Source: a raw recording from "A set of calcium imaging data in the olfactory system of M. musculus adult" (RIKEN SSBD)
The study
In vivo two-photon GCaMP imaging of sensory neurons, their axon terminals in olfactory bulb glomeruli, and mitral/tufted cells, comparing activity during nasal airflow and during odors at several dilutions.

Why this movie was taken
It is one recording of many in the odor series. A living, tracheotomized adult mouse expresses GCaMP3 (brighter when calcium rises) in mitral/tufted cells; imaging of their dendrites in glomeruli is inferred. Octylamine 1:100 (inferred from a label) is given for 12 s. Onset near 55 s is inferred from signal timing, not recorded. Artificial sniffing, one cycle per 0.6 s, is also inferred. Both panels show the same 509 x 24 µm strip, 0.66 µm per pixel. Top: fluorescence, lightly smoothed. Bottom: dF/F against the 48-53 s mean, blurred 4 µm: black no change, red +30%, yellow +80%, white +150% or more, blue -25%, cyan -50%. 264 frames, 0.106 s apart, each the mean of 3 scans, cover 48.0-75.9 s. Motion, bleaching and detector offset are uncorrected.

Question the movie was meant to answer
Does mitral/tufted cell calcium change around the odor exposure and sniff cycles, and if so when, where and in which direction?

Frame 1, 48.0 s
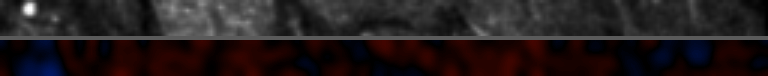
Mitral and tufted cells, the output neurons of the olfactory bulb, are near their resting calcium level in this living mouse. Each usually sends one apical dendrite into a single glomerulus, where it branches into a tuft and receives glutamate from sensory axons that share one odorant receptor. Periglomerular and short-axon cells inhibit these tufts, and granule cells inhibit the lateral dendrites, so in other studies an odor can either excite or suppress a given output cell. Sensory neurons also respond to airflow itself, so artificial sniffing alone could drive some rhythmic activity.

GCaMP3 reports calcium entering with spikes and synaptic input; falling calcium would suggest less ongoing firing. The experiment asks which tufts respond to octylamine, in which direction, and whether they follow the sniffs.

A brighter, finely textured patch about 80 µm wide is probably the tuft neuropil of one glomerulus, and the darker gaps beside it may be vessels or glomerular borders. The compact bright spot, roughly 8 µm across, could be a small cell body or a heavily labelled process. Weak, scattered deviations above and below baseline show no coherent glomerular response; they could be noise, slight motion or spontaneous activity, and one frame cannot reveal sniff locking.

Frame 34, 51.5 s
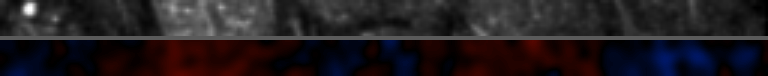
Mitral and tufted cells are already following the artificial sniffs before any odor response. GCaMP3 in the brighter glomerulus swings about 10% above and below its mean every 0.6 s, peaking near 48.4, 49.1, 49.7, 50.2, 50.9 and 51.4 s with nearly equal size. A dimmer territory roughly 95 µm wide, probably a second glomerulus, follows at about half that amplitude and almost in step, within 0.05 s. The regularity and the match to the sniff period favor airflow-driven input over spontaneous bursts; in other work, respiration-locked bulb activity arises mainly from mechanosensitive sensory neurons [PMC8007577].

The rhythm fills the tuft neuropil and stops at glomerular borders. The tissue between these two glomeruli scarcely follows it, and neither does the tissue beyond the second one, so sniff-driven motion of the whole field is unlikely. Glomeruli therefore differ in how strongly airflow alone drives them, perhaps because their receptor types differ in mechanical sensitivity or resting drive.

Later odor responses must be judged against this rhythm, cycle by cycle.

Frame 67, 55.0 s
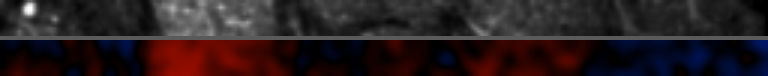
Tufts in the two airflow-following glomeruli keep their sniff rhythm without change. GCaMP3 in the brighter glomerulus peaks near 52.0, 52.7, 53.3, 53.8, 54.5 and 55.0 s, reaching 6-15% above its mean and dipping 4-11% below between peaks. The second glomerulus peaks on the same sniffs at 4-9%, except for a barely visible peak near 52.0 s. The 53.3 s rise is simply the largest in this train. The rise under way at 55.0 s comes at the expected time and size, so it is another sniff and not yet an odor response.

Such regular input probably arrives as sensory axons release glutamate with each airflow pulse, and the indicator decays quickly enough between sniffs for single cycles to remain visible. Tissue between the two glomeruli again stays nearly flat, which argues for input reaching particular glomeruli.

Tissue beyond the second glomerulus wanders between about -7% and +10% with almost no sniff rhythm, so its brief dips do not show lasting suppression.

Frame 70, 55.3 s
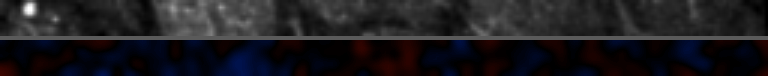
Tufts in both airflow-driven glomeruli are in the falling phase of one ordinary sniff cycle. GCaMP3 in the brighter glomerulus holds at about 13% above its mean until 55.1 s, passes 8% at 55.2 s and reaches slightly below the mean at 55.3 s; the second glomerulus falls alongside it, from about 8% to baseline. Sensory input has probably paused between airflow pulses while the tufts clear or buffer calcium.

The fall is no faster than those after earlier sniffs, up to about 9-10 percentage points per 0.1 s, so it needs no focus shift or added inhibition to explain it. GCaMP3 decay in other cells can be about 0.2 s [PMC4630588], compatible with following a 0.6 s rhythm, although the indicator still blunts it.

No glomerulus yet departs from its earlier pattern, so octylamine has had no visible effect.

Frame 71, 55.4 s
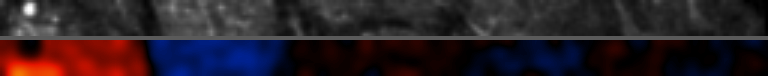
Mitral and tufted cells in the territory holding the compact bright spot begin the first response clearly unlike the earlier sniff rhythm. GCaMP3 there jumps by about 20% within 0.1 s, and by 40-50% in one patch beside the spot, whereas earlier sniffs moved this tissue only a few percent. The rise stops at the dark gap, as expected if octylamine-activated sensory axons excite the tufts of one glomerulus. The spot itself barely changes, so it may be an unresponsive cell or heavily labelled process.

Across that gap, the brighter glomerulus sinks to about 11% below its mean. That equals the troughs between earlier sniffs and arrives when a trough is due, so it is not yet evidence of inhibition.

The second glomerulus is also near an ordinary trough. The timing fits octylamine arrival, but one frame cannot show that the response lasts.

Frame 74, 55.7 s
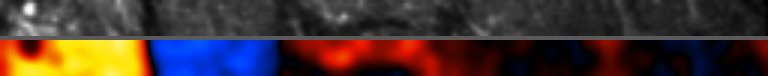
Mitral and tufted cells now give glomerulus-specific responses that break from the earlier airflow rhythm. In the tufts around the compact spot, GCaMP3 climbs from about 20% at 55.4 s to 84% above baseline by 55.7 s, slowing toward the end, probably through octylamine-driven glutamate release onto tufts of one glomerulus. The spot rises far less, about 12%, some of which may be spill from its surroundings, so it still looks unresponsive.

The brighter glomerulus instead misses its next sniff-driven peak. It should be rising by now, yet it passes below its earlier troughs to about 22% under the mean while the second glomerulus still shows a small peak. Its ongoing airflow-driven activity has therefore been cut off, by local inhibition or by loss of sensory drive.

The tissue between those two joins late, from about 3% to 25% on average and 30-40% in patches, and a thin strip at the far edge of the second glomerulus rises by about 10%. Later or weaker sensory input could explain the lag.

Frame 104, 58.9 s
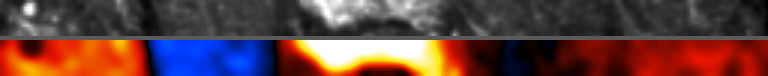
Mitral and tufted cells now respond with different time courses and different sniff locking in neighbouring glomeruli. The late-joining glomerulus takes a small step near 55.7 s, then one sniff later jumps past 100% by 56.3 s and exceeds the 150% limit of the scale from about 56.7 s. Its tufts end sharply at a dark, weakly responsive arc, perhaps a vessel or border. The latest of the early responders is thus the strongest, which makes my weak-input explanation for its lag less likely.

Tufts around the compact spot peak again at about 81% at 56.3 s, then swing by roughly 12% each way with every sniff around a mean that slips from about 65% to 54%. Receptor adaptation, reduced glutamate release or growing inhibition could explain the decline.

The glomerulus between them bottoms near 27% below its mean from 56.2 to 57.5 s, and its sniff rhythm disappears, which favors silenced ongoing activity over a focus shift. It begins recovering, to -20% by 58.8 s, as a faint rhythm returns.

More distant tissue, near baseline until 57.4 s, climbs to about 20% by 58.9 s, already with sniff-sized steps, which suggests delayed excitation.

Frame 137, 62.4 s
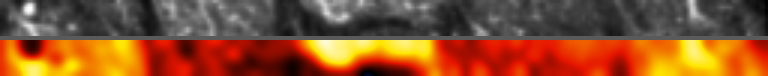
Mitral and tufted cells are shifting the balance of their responses, and most now follow the sniffs, while octylamine, by its inferred timing, is still present. Suppression lifts smoothly across the middle glomerulus: GCaMP3 averaged over a sniff climbs from about 20% below baseline at 58.9 s to near baseline by 61 s and about 15% above by 62.4 s, and its rhythm regrows to about 5%, roughly 0.1 s later in the cycle than before the odor. The strongest glomerulus weakens from above 150% to a sniff average near 100%. Its declining output may release its neighbour from inhibition, but returning sensory drive or rebound firing could do the same.

The most distant territory rises to about 70%, above 100% along one process. Its sniff peaks come nearly half a cycle away from those around the spot, while the strongest glomerulus peaks about 0.24 s after them. Such different phases argue against shared motion or out-of-focus signal. Tufts around the flat compact spot swing between about 40% and 80% with each sniff around a nearly steady mean, so one bright moment there is not a recovery.

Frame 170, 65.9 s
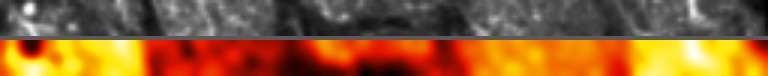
Mitral and tufted tufts keep redistributing activity, paced by the sniffs, while octylamine is, by inferred timing, still present. In the glomerulus that had responded most strongly, the sniff-averaged GCaMP3 falls from about 100% to 46% above baseline by 65.2 s, then recovers slightly. Its excitation is probably waning through receptor adaptation, reduced glutamate release or growing inhibition.

Other glomeruli rise meanwhile, arguing against falling odor concentration alone. Tufts around the compact spot climb gradually from a mean of about 60% to 75%, swinging between roughly 50% and 96% with each sniff. The most distant tufts approach 100% on average and exceed that along the bright process. The broad territory between the fading and distant glomeruli, the second airflow-driven glomerulus seen before the odor, rises from about 25% to 45%, and its sniff swings, 11% either way, are twice their pre-odor size.

The middle glomerulus reaches 32% at one sniff peak near 63.6 s, but its sniff average only slips from about 22% to 15%. It gains nothing as its neighbour fades, which weakens my suggestion that the neighbour's decline released it from inhibition.

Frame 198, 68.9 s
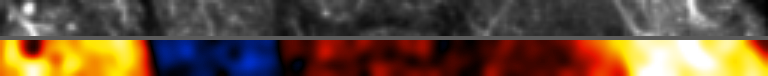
Mitral and tufted cells reorganize together from about 67.2 s, 12 s after the first odor response, as expected if octylamine is now withdrawn. Up to then the swings are ordinary sniff cycles, including the middle glomerulus touching baseline near 66.9 s while the strongest glomerulus peaks about 0.2 s after it. Then the middle tufts fall from 16% above baseline to about 12% below by 68.0 s and largely lose their rhythm. The formerly strongest glomerulus drops from a last large peak of about 77% at 67.4 s to 9% by 68.3 s. Both fall, which further weakens the idea that one controls the other.

The broad territory falls from about 60% to 10%, leaving one thin process elevated, probably a single dendrite whose calcium clears more slowly than the surrounding tufts. The most distant tufts instead surge from about 100% to 130-135%, and above 150% locally, perhaps an off-response released from inhibition.

Tufts around the flat spot keep a mean near 70%, but their sniff swings shrink from about 15% to 6%. Their calcium thus outlasts the odor while losing its pacing. Opposite, bordered changes beside stable structures argue against focus shift.

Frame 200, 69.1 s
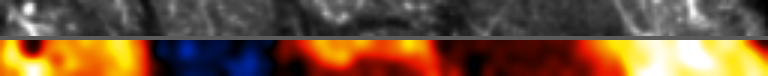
Tufts in the formerly strongest glomerulus become strongly active again about 1.7 s after the apparent odor end, so their collapse was a pause of about two to three sniffs and not the end of their activity. GCaMP3 climbs from about 14% above baseline at 68.9 s to 26% at 69.0 s and 56% at 69.1 s. A small rise of about 20% near 68.7 s came one sniff earlier, so sniff-driven input was probably already returning. The new rise fills the tufts and stops at the glomerulus's far border, as expected for synchronous input to one glomerulus.

Lingering octylamine, now perhaps at a lower concentration, could drive it, as could recovery from adaptation or from inhibition. Intrinsic tuft bursting is possible, but a rise spaced one sniff after the last needs no such explanation.

The middle glomerulus stays about 6-8% below baseline on average, deeper in small patches. Tufts around the flat spot and the most distant tufts hold, and the broad territory stays near 10%, so a field-wide focus shift is unlikely.

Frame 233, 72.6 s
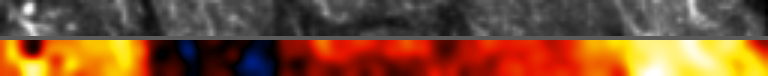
Mitral and tufted cells partly recover and partly stay active, several seconds after the inferred odor end. The formerly strongest glomerulus answers every sniff: GCaMP3 peaks near 69.2, 69.9, 70.4, 71.0, 71.6, 72.2 and 72.8 s, reaching about 104% at 69.9 s and then shrinking sniff by sniff to about 45%. Such pacing favors repeated sensory input, perhaps from octylamine clearing slowly from the nose, over one long tuft depolarization.

The middle glomerulus recovers to near baseline by about 71 s while this neighbour is strongly active, leaving two lower patches, and gains no more as it fades. Its airflow rhythm is only about 3%, a third of its pre-odor size, and comes about 0.2 s later in the sniff cycle than it did then, so its sensory drive or inhibition has not returned to normal.

The broad territory climbs from about 10% to 27% with a rhythm of similar size. Its thin process fades by 69.7 s as slowly cleared calcium would. Tufts around the flat spot hold near 70% but have almost lost their sniff rhythm by 72 s, and the most distant tufts decline slowly from about 130% to 115%.

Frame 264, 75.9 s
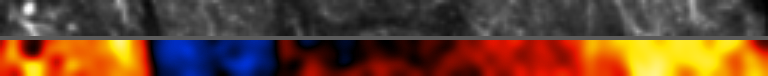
Mitral and tufted tufts are winding down at different rates, about 9 s after the inferred odor end. In the formerly strongest glomerulus, GCaMP3 falls from 30-45% above baseline to about 13% by 74.1 s and near 5% from 74.7 s, and its sniff peaks fade to about 1%, so its late activity has nearly ended. The middle glomerulus sinks with it, from near baseline to a sniff average about 7% below, reaching -12% at the last frame. Falling alongside its neighbour again argues against inhibition from that source. Its rhythm remains weak, about 3%, so reduced airflow drive could explain the low level: the reference includes its pre-odor sniff peaks, and quieter tufts would sit below it. Bleaching could also contribute.

The most distant tufts fade from about 115% to 85-90% while their sniff rhythm becomes visible again. Those around the flat spot ease from about 67% to 58% with almost no rhythm, and the broad territory holds near 28% while keeping its rhythm of about 4%. Lingering octylamine or slow network excitation probably sustains them. Bordered, bidirectional responses thus outlast the inferred odor, and each glomerulus recovers its sniff locking separately.

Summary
Mitral and tufted cells carry the olfactory bulb's output. Each usually sends one apical tuft into a glomerulus, where sensory axons excite it and local interneurons can inhibit it. Before the odor, GCaMP3 in the brightest resting glomerulus swung about 10% either way with every 0.6 s sniff, and a second, dimmer glomerulus followed at half that size. From 55.4 s, neighbouring territories diverged. Tufts around the compact spot rose past 80% with sniff-paced swings. The brightest resting glomerulus missed its next sniff peak, sank to about 27% below its mean and lost its rhythm until about 57.5 s. A third glomerulus took a small step, then exceeded 150% from 56.7 s. By 62.4 s it was weakening, the suppressed glomerulus had risen above baseline, and the most distant tufts had become active. From 67.2 s, 12 s after onset, the suppressed glomerulus sank again, the second glomerulus collapsed and the distant tufts surged. At 75.9 s excitation and a small deficit persisted. Octylamine input, adaptation, inhibition and lost airflow drive could produce these sequences; the movie does not separate them.

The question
Largely answered. Calcium changes strongly around the inferred odor exposure, in both directions and with glomerular borders. Three other recordings of this field, labelled with the same odor and dilution, show the same order and directions with onset and offset within about 0.5 s, which ties them to the stimulus; a blank-odor control and a stimulus record are still missing. Rhythm at the inferred sniff period is also clear: 0.60 s before, during and, in some glomeruli, after the odor. Glomeruli peak at different phases; during odor the strongest peaks about 0.24-0.32 s after the tufts around the spot. No sniff trace is given, so the phases are relative, and GCaMP3 blunts the swings. Percentages are probably minimum values because the detector offset was not subtracted.

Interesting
1. The middle glomerulus loses both its calcium level and its airflow rhythm at onset, recovers above baseline with peaks about 0.1 s later in the cycle, then falls again after 67.2 s, and its weak rhythm comes about 0.2 s later than before odor. The sequence and shifts recur in the other trials, so I am confident of them. Inhibition or lost sensory drive could cause this; in other work, suppressed tuft calcium nearly always came with reduced glutamate input [PMC8059884]. Imaging terminals here, with and without GABA receptor block, would test it.

2. The most distant tufts respond about 2 s late and surge from 67.2 s. This could be an off-response released from inhibition, or delayed network excitation. The surge is clear and repeats across trials; its link to offset rests on the 12 s spacing. Varying odor duration would test it.

3. The formerly strongest glomerulus falls to about 9% by 68.3 s, then answers every sniff from 69.1 to about 72.8 s with peaks that shrink from about 104% to 45%. Lingering odor or recovery from adaptation could cause this. I am confident the events are real, since they recur in the other trials. Measuring odor at the nose, with glutamate imaging, would test the cause.

4. Tufts around the spot stay near 70% after the odor but nearly lose their sniff rhythm, while the second glomerulus keeps a small one. A steady calcium level thus does not imply continued sniff-paced input; persistent depolarization or slow calcium clearance could hold it. Electrical recording would separate these.

